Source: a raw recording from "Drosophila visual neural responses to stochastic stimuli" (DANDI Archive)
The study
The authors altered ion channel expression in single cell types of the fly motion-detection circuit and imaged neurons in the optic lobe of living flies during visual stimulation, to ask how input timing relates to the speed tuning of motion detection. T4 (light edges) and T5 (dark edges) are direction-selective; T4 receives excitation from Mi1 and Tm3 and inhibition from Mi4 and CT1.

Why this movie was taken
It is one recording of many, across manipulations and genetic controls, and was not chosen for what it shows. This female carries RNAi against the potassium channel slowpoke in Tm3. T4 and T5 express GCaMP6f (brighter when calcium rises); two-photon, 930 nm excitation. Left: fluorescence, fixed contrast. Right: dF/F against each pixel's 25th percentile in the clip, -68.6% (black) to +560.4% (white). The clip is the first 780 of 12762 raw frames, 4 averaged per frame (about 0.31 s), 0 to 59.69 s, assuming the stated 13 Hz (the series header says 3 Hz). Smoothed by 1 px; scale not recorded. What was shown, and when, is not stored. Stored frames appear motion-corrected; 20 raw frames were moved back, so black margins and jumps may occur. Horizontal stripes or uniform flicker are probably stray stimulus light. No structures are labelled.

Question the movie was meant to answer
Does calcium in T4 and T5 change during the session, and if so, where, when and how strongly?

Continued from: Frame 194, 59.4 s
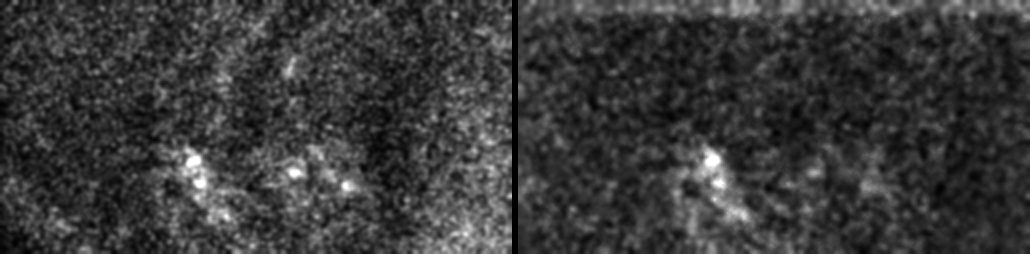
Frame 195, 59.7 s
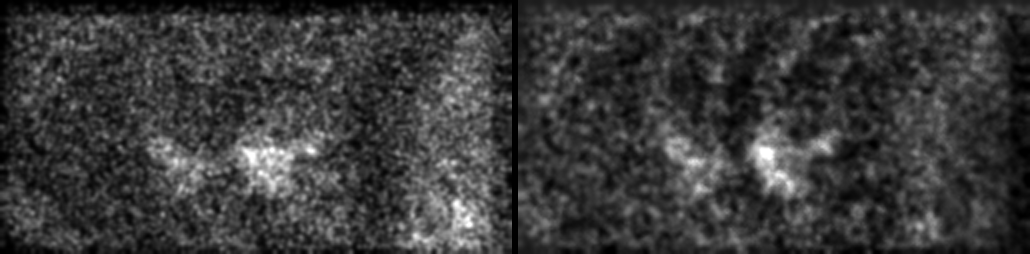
T4 or T5 activity is probably falling in the strand farthest from the gap while it grows in a strand nearer to it, so the nearer one may be recruited slightly later. The farther strand's bright swellings have become a weaker, diffuse patch, while the nearer strand's small spots have become a broad, bright cluster with a side branch. In the sweep at 11 to 12 s, too, the outer strand was ahead by 12.0 s.

The tissue also moved: the strong band's edge and both sets of clumps shift in roughly the same direction, away from the band. This step therefore says little about travel along the strands, and arbors now over dim baseline pixels inflate dF/F. Simple translation does not explain opposite raw brightness changes in the two strands, though tilt could. The strong band's faint patchy gain probably reflects displacement.

Sweeps near 11, 34, 46 and 59 s, a weak one near 23 s and several stationary episodes show repeated, brief calcium rises confined to the middle zone. Without the stimulus record, no effect of slowpoke knockdown can be inferred.

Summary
T4 and T5 compute motion by combining inputs with different delays from neighbouring points in visual space: T4 for light edges, T5 for dark ones. Slowpoke knockdown in Tm3 should alter one excitatory input to T4. Here, GCaMP6f shows arbors mostly near rest, interrupted by brief activity in the middle zone, which contains four parallel strands of neurites. Activity sweeps along strands from one margin at 10.8 to 12.9 s, weakly at 22.8 to 24.3 s, and from 58.8 s until the clip ends. It sweeps the opposite way at 33.8 to 35.7 s and 45.8 to 47.4 s. Sweeps one way light the outermost strand, and sweeps the other way light the second; the third joins the four strong sweeps. Stationary rises occur in the strand beside the dim gap near 8, 32 and 56 s, and in the third strand at 24.9 to 27 s and 48 to 50 s. The brain jumps at times, giving outline-like dF/F (10.2, 35.4 s), but it is nearly still during most sweep steps. A field-wide brightening, dim gap included, is probably screen light.

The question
Largely answered for where, when and how strongly; the cause is inferred. Calcium probably rises briefly and locally in the four middle-zone strands at the times above. The best evidence is 11.4 to 12.6 s and 34.2 to 35.1 s: fronts cross much of the strand length while the anatomy moves by only a few hundredths of that distance, and sites fade in place within about 0.3 to 0.6 s. Each sweep crosses most of the visible length in about 2 s. Local dF/F reaches the top of its scale, +560%, in still frames (12.0, 34.5 s), but stray light and dim baselines make amplitudes approximate. The stray light lifts the median dF/F from about -10% to about +70%, with plateaus near 13 to 21 s and 36 to 45 s, so slow rises should not be read as calcium. The strong band shows no sustained response above this light. Four other flies, including two labelled as driver controls, show sweeps in matching windows, with opposite directions near 11 and 34 s. A shared stimulus is therefore likely, and drift or tilt cannot be the main cause. T4 and T5 cannot be separated, and no knockdown effect can be judged; times assume 13 Hz.

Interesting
1. Opposite sweeps use different strands, as expected if the strands hold arbors preferring opposite directions. Four strands would match the four lobula plate layers, one per cardinal direction (PMC6361130), though the third responds to both sweep directions. Confident of the strand difference, unsure of the anatomy. Test: image with a layer marker while moving edges in four directions.

2. Sweeps in one direction come in pairs about 12 s apart, the first as the field-wide light rises and the second as it falls. A light edge followed by a dark edge would do this, engaging T4 and then T5. Moderately confident of the timing, unsure of the cause. Test: align recordings with stimulus logs, using separate T4 and T5 drivers.

3. Stationary rises differ by strand: beside the gap when the light rises, in the third strand when it falls. These may be responses to motion along another axis, or to luminance itself. Low confidence. Test: present full-field steps and orthogonal edges separately.

